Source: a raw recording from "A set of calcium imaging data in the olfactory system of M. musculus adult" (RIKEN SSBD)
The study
In vivo two-photon GCaMP imaging (Olympus FV1000) of the adult mouse olfactory system, from sensory neurons to mitral/tufted cells, comparing activity during nasal airflow and during odors at several dilutions.

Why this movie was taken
It is one recording of many, not selected for what it shows. It films olfactory bulb glomeruli, with signal inferred to come from mitral/tufted cell dendrites; GCaMP variant and mouse line are not given. Odor is benzaldehyde 1:2000 (inferred from the label 'bz2000'), with artificial sniffing at one cycle per 0.6 s (inferred). Odor times are not recorded; onset at about 43 s is inferred from signal timing in sampled trials of the series, and the end is unknown. Both panels show the same 509 x 24 µm strip, 0.66 µm per pixel. Top: gray fluorescence, fixed contrast, lightly smoothed. Bottom: dF/F against the mean of 36-41 s: black no change, red +30%, yellow +80%, white +150% or more, blue -25%, cyan -50%; 4 µm blur, detector offset not subtracted. There are 264 frames, 0.106 s apart, each the mean of 3 scans, from 36.0 to 63.9 s of a 70 s recording. Motion and bleaching are uncorrected, so shifts or drift can mimic signal changes. No glomerulus is labelled.

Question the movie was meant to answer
Does fluorescence in this strip change around the inferred odor period or with the sniff cycle, and if so where, when and in which direction?

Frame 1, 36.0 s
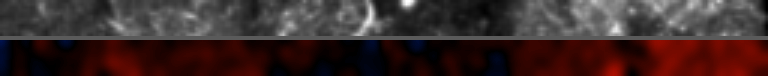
The strip crosses the olfactory bulb's glomerular layer, where the axons of sensory neurons sharing one odorant receptor converge on the apical dendritic tufts of mitral and tufted cells. Sensory terminals release glutamate; the tufts depolarize and calcium enters through voltage-gated channels and NMDA receptors, which GCaMP reports, while periglomerular and short-axon cells restrain the response. Airflow alone can drive this input: in other work about half of all glomeruli respond to odorless airflow [PMC13116878]. The 0.6 s artificial sniff may therefore pace glomeruli before benzaldehyde adds to, or suppresses, selected ones.

Here, dendritic tufts probably form the patches of tangled, fluorescent neuropil, separated by a dimmer stretch that could be sparsely labelled neuropil, interglomerular tissue or a vessel. Beside it lie a bright curved process and a compact bright body, perhaps a juxtaglomerular soma and a dendrite.

The tissue is in its pre-odor state but not uniformly at its mean: the neuropil at one end sits about 13% above its 36–41 s average, two other patches are raised by about 6–8%, and the dim stretch is near zero. That confinement to neuropil fits ongoing, perhaps sniff-driven, dendritic calcium, but one frame cannot separate a sniff peak from spontaneous activity, drift or bleaching.

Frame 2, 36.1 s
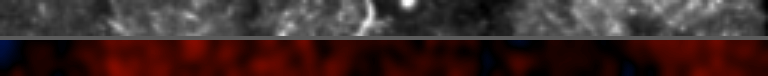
The neuropil patches move in opposite directions over this tenth of a second, still well before the inferred odor. The two patches on the far side of the curved process rise modestly, to roughly 8–10% above baseline and about 15% in places. The patch just across the dim stretch falls back to near its mean, and the end patch eases but stays about 9% up.

Glomeruli fed by different receptors can peak at different phases of the sniff, as mitral and tufted cells do in other work, so this could be one group of tufts filling with calcium as another clears it. One step cannot show that. A bright spot in the falling patch dims without much change of shape, so slight axial tissue movement remains an alternative.

The dim stretch now also reads slightly positive, which weakens my earlier point that the signal is confined to neuropil. Repetition every 0.6 s would be the real test of sniff coupling.

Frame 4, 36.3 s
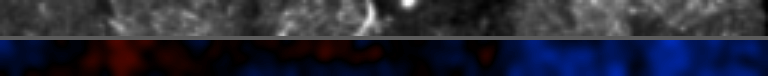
The glomerular tufts now lose signal in sequence, which fits calcium clearing after a shared bout of input, perhaps one sniff. The two patches beyond the dim stretch go first: the end patch drops from about 9% above its mean to roughly 10% below within 0.2 s, and its neighbour ends just as low. The patches on the curved process's side stay raised for about a tenth of a second longer, then settle near their mean, with one edge still positive.

So the opposite movements I described earlier look more like a lag between glomeruli than opposing responses. If sniffing paces them, falling below a mean taken over many sniffs marks a trough, not necessarily inhibition.

The process and patch textures barely shift sideways, which argues against lateral motion, but the dim stretch fades too, so axial tissue movement from heartbeat or breathing remains possible. A rise in the same order within about 0.6 s would favour sniff coupling.

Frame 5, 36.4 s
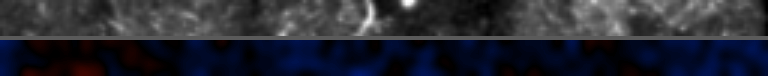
The glomeruli on the two sides of the dim stretch change in opposite directions again, still in the pre-odor period. The two far patches, lowest a tenth of a second ago at about 10% below their mean, recover to within a few percent of it. The tufts beside the curved process slip from about their mean to about 4% below, while a small positive area persists near the opposite end.

The far tufts fell first and now recover first, which supports the lag suggested earlier. Their low point comes about 0.3 s after their high one, half of a 0.6 s sniff, so renewed calcium entry with the next inhalation is likely. The swing, about 20% from peak to trough, is well above frame-to-frame noise, although half a cycle is not yet a rhythm.

The dim stretch is now also weakly negative, so axial tissue movement remains an alternative to calcium. Sniff pacing predicts a far-side peak near 36.6 s, then the other patches.

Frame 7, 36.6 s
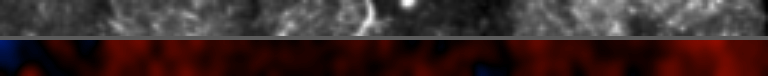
The mitral and tufted tufts appear to be refilling with calcium in the order they emptied, which is what a new sniff would predict. The two patches beyond the dim stretch go first, swinging within 0.1 s from slightly below their mean to roughly 9–11% above it. The end patch then holds while its neighbour eases. The broad patch farther from the curved process reaches about 8% a frame later, and the tufts beside the process rise more weakly, to about 4%; only the tissue at the extreme opposite edge stays negative.

The far side is thus high again about 0.6 s after its first high point, as sniff pacing predicted. A lag between glomeruli could reflect differences in receptor sensitivity to airflow or in local inhibition. A quick rise also suits GCaMP better than the earlier quick fall.

Still, one repeat is not a rhythm. The dim stretch turned weakly positive too, from its own sparse labelled neuropil, from out-of-focus neuropil light or from axial tissue movement, perhaps with breathing.

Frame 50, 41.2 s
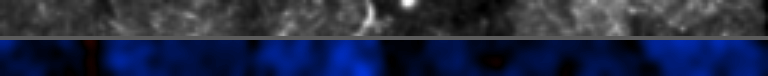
The glomeruli are still cycling at the sniff rate, once every 0.60 s, and their resting state has not visibly changed in 4.6 s. The current frame is another trough, with most tufts and the curved process about 5–15% below their mean. It follows a similar trough roughly 0.6 s earlier, and the intervening peak resembles the one near 36.6 s.

Two timing groups stand out over these cycles. The patch just beyond the dim stretch and the end patch rise almost together, the first ahead by only about 0.03 s, and both the broad patch and the tufts beside the curved process peak about 0.1 s later. The dim stretch swings by only 3–4% either side of its mean, but does so regularly, so a vessel is less likely there than sparsely labelled neuropil.

This recurrence strengthens the case for airflow-paced dendritic calcium, probably with glomerulus-specific delays from receptor sensitivity or local inhibition. The differing phases with little sideways shift make whole-field movement less likely, though axial breathing motion at a similar rate remains possible. The tissue at the near-side edge hardly cycles at all, so it may receive little airflow input. No added odor-like response is visible.

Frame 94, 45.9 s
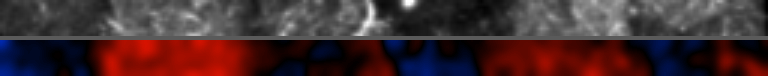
Benzaldehyde probably reaches the epithelium at about 43.6 s, because three glomeruli are recruited within two or three frames, far beyond their airflow cycle. The dim stretch and the bright body flare first and briefly, by about 14%. The patch just beyond the dim stretch and the end patch follow at 43.7 s, climbing to about 40% and 30% above their means, and the broad patch farther from the curved process a frame later. The broad patch is strongest on the second sniff, about 55% up on average and 75% in places, with a sharp border. The tufts beside the curved process stay 5–12% below their mean during that first sniff, so the drive is receptor-specific, not a movement of the whole field.

The response then settles. By 45.9 s the broad patch cycles from about 10% to 33%, so each sniff renews input before dendritic calcium and GCaMP relax, leaving a sustained component beneath the phasic one. The patch beyond the dim stretch has already lost half its rise, and its sniff peaks have slipped out of register with the end patch, which they had matched before. The end patch swings from near its mean to about 27%.

The dim stretch is now slightly below its mean and has nearly lost its sniff ripple, perhaps an early sign of suppression.

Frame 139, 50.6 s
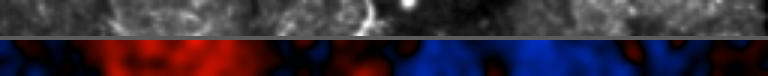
Benzaldehyde's effect now divides the glomeruli more sharply: one stays excited while another has fallen below its starting level. The broad patch farther from the curved process still swings from roughly 5% to 33% above its pre-odor mean, so its receptors are probably still being driven with each sniff. The patch just beyond the dim stretch loses its rise by about 47.5 s and now cycles from about its mean to 12% below, so its excitation was transient. The end patch still rises with each sniff, but only to about 18%, down from 27%.

The dim stretch has sunk to a steady 8–9% below its mean, and its sniff ripple is almost absent although neighbouring patches still pulse strongly. Lost out-of-focus light or bleaching would not silence the rhythm so selectively, so sparsely labelled dendrites there are probably being suppressed. Periglomerular or short-axon cells could do this, but in other work suppressed mitral/tufted calcium nearly always came with reduced glutamate input [PMC8059884], so weaker sensory drive is at least as likely.

Timing has changed too. The dipped patch now peaks about 0.1 s before the end patch, against about 0.03 s before the odor, and the broad patch still follows the end patch by about 0.1 s.

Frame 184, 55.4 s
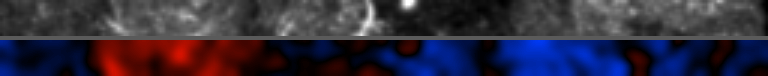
Benzaldehyde's selective pattern persists, but the excited glomerulus now empties almost fully between sniffs. The broad patch still peaks about 28–30% above its pre-odor mean for most of this interval, and about 23% on the latest sniff, while its trough slips from about 5% to 1–3%. Phasic input therefore seems largely intact while the last of the sustained component fades, perhaps because sensory neurons are adapting or presynaptic inhibition is trimming their release.

The end patch drifts down as a whole: its trough has slipped to about 10% below its mean and its peak from about 18% to 13%. Bleaching or slow axial drift could therefore explain part of the lower floors.

The patch just beyond the dim stretch now only touches its mean at each peak and falls about 15% below it between sniffs. It still rises with each sniff and still leads the end and broad patches, so its tufts are not silenced. Its low level fits continued adaptation or inhibition. The dim stretch, by contrast, stays about 8–10% down with hardly any sniff ripple, as if its airflow drive were held off for as long as the odor lasts.

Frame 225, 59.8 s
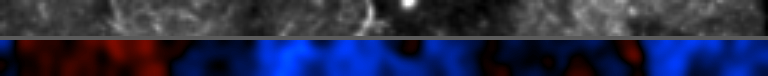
The benzaldehyde drive switches off at about 55.5 s, while the sniff-rate rhythm survives. The broad patch falls from 24% above its mean to slightly below within about 0.3 s, skips its next sniff peak, and undershoots to about 12% down near 56.2 s before cycling around its mean again with a smaller ripple. So abrupt an end fits odor removal better than adaptation. The end patch loses its raised peaks at the same moment.

Other tufts react in the opposite direction. Those in the patch beside the curved process rise to about 12% above their mean between 56 and 57.2 s, and the patch beyond the dim stretch again peaks about 5% above its mean, which fits release from odor-driven suppression. The tufts beside the curved process, and the process itself, then sink together to about 15–20% below by 59 s, inside sharp borders and with little change of texture, so this may be a glomerulus-specific loss of activity, perhaps lateral inhibition.

The near-side edge climbs to about 17% above its mean near 58.8 s, and the broad patch's outer half to about 16%, so bleaching alone cannot explain these late shifts. Texture has changed modestly in several patches, most in the end patch, so slow axial drift may contribute; I would call none of them rebound or inhibition with confidence.

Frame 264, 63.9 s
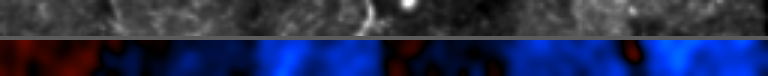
The benzaldehyde-like excitation is gone, yet the sniff rhythm continues. The broad patch no longer has its raised outer half: it cycles between about 10% below its pre-odor mean and just above it, at about half the ripple it had during the excitation, so its tufts probably receive little more than airflow input.

The dim stretch comes back. It rises from 9–10% below its mean to about its mean between 61 and 62.5 s, and its sniff ripple returns to about 2% after more than 15 s of near-silence. Bleaching cannot reverse, so this looks like lifted suppression, although slow axial drift is not excluded.

The patch beyond the dim stretch is low again, about 5–17% below its mean. It still fills first, the end patch follows about 0.1 s later, and the broad patch another 0.1 s after that. That is not its pre-odor timing, when it led the end patch by only 0.03 s, so odor exposure seems to have left a lasting shift in this one glomerulus.

The end patch and the tufts beside the curved process stay below their means throughout, by about 15–20%. Lingering inhibition is possible, but bleaching or axial drift could do this. The near-side edge remains 5–18% up and now cycles with the sniff, so uniform bleaching is not the whole explanation.

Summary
Receptor-specific sensory axons drive mitral and tufted dendrites in each glomerulus, and GCaMP reports the resulting calcium. From 36 to about 43.5 s the glomeruli cycled every 0.60 s, by about 6–11% either side of their means, probably through airflow-driven input. At about 43.7 s three glomeruli were recruited within two or three frames: the patch beyond the dim stretch (about 40%), the end patch (about 30%) and the broad patch, which peaked on the second sniff near 44.4 s at about 55% on average and 75% locally. The broad patch relaxed within about two seconds to a sniff-modulated plateau, whose troughs slowly deepened. The patch beyond the dim stretch lost its rise by about 47.5 s and then sat below its mean. The dim stretch, after a brief flare, fell and nearly lost its sniff ripple until about 61 s. At about 55.5 s, some 20 sniffs after onset, the broad plateau collapsed within one sniff and undershot until about 57–58 s. Late losses in the end patch and the tufts beside the curved process may be partly bleaching or axial drift.

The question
The movie answers most of it. Fluorescence increases in three patches from about 43.7 s, soon after the inferred onset; the increase is sustained in the broad patch until about 55.5 s, weaker and declining in the end patch, and brief in the patch beyond the dim stretch. It decreases in the dim stretch from about 45.5 s. The tufts beside the curved process hardly change until after 55.5 s. Benzaldehyde is the probable cause, given the abrupt start and stop and the sharp borders, but the movie has no valve record or blank trial. Sniff-rate cycling is clear before, during and after this period. Lateral movement stays below about 0.2 µm, and the patches' differing phases argue against whole-field movement, although axial breathing movement is not excluded.

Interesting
1. The broad patch peaks on its second sniff, then loses sustained calcium while sniff peaks persist. Sensory adaptation is a good candidate, since in other work glomerular habituation to prolonged odor was mainly peripheral [PMC4585128]; presynaptic inhibition is another. I am sure of the time course, not the cause. Imaging sensory terminals alongside the tufts, with and without GABA-B block, would separate them.

2. The patch beyond the dim stretch changes its timing for good. It leads the end patch by about 0.03 s before the odor, but by about 0.11 s late in the odor and after it, while the other patches keep their phase much more closely. The shift is clear; the cause is not. Reduced late-phase input or inhibition that cuts each response short could do it, and mitral cells are known to advance in phase when excited [PMC7378796]. Faster scans aligned to recorded airflow, with a glutamate sensor, would test it.

3. The dim stretch loses both its level and its sniff ripple during the odor, and both largely return at 61–62.5 s, about six seconds after the excitation ends. This is the best candidate for suppression, because bleaching and stray light from pulsing neighbours would not do it. Reduced glutamate input accompanies most suppressed mitral/tufted responses in other work [PMC8059884], so lateral inhibition need not be the cause. Confidence is moderate; a calcium-independent reference fluorophore and repeated trials would test it.

4. When the broad patch collapses, tufts beside the curved process rise for about a second, then fall by 15–20% as a unit. Release from inhibition followed by renewed inhibition would fit, but so might axial drift. Confidence is low in one trial; a blank trial would test it.

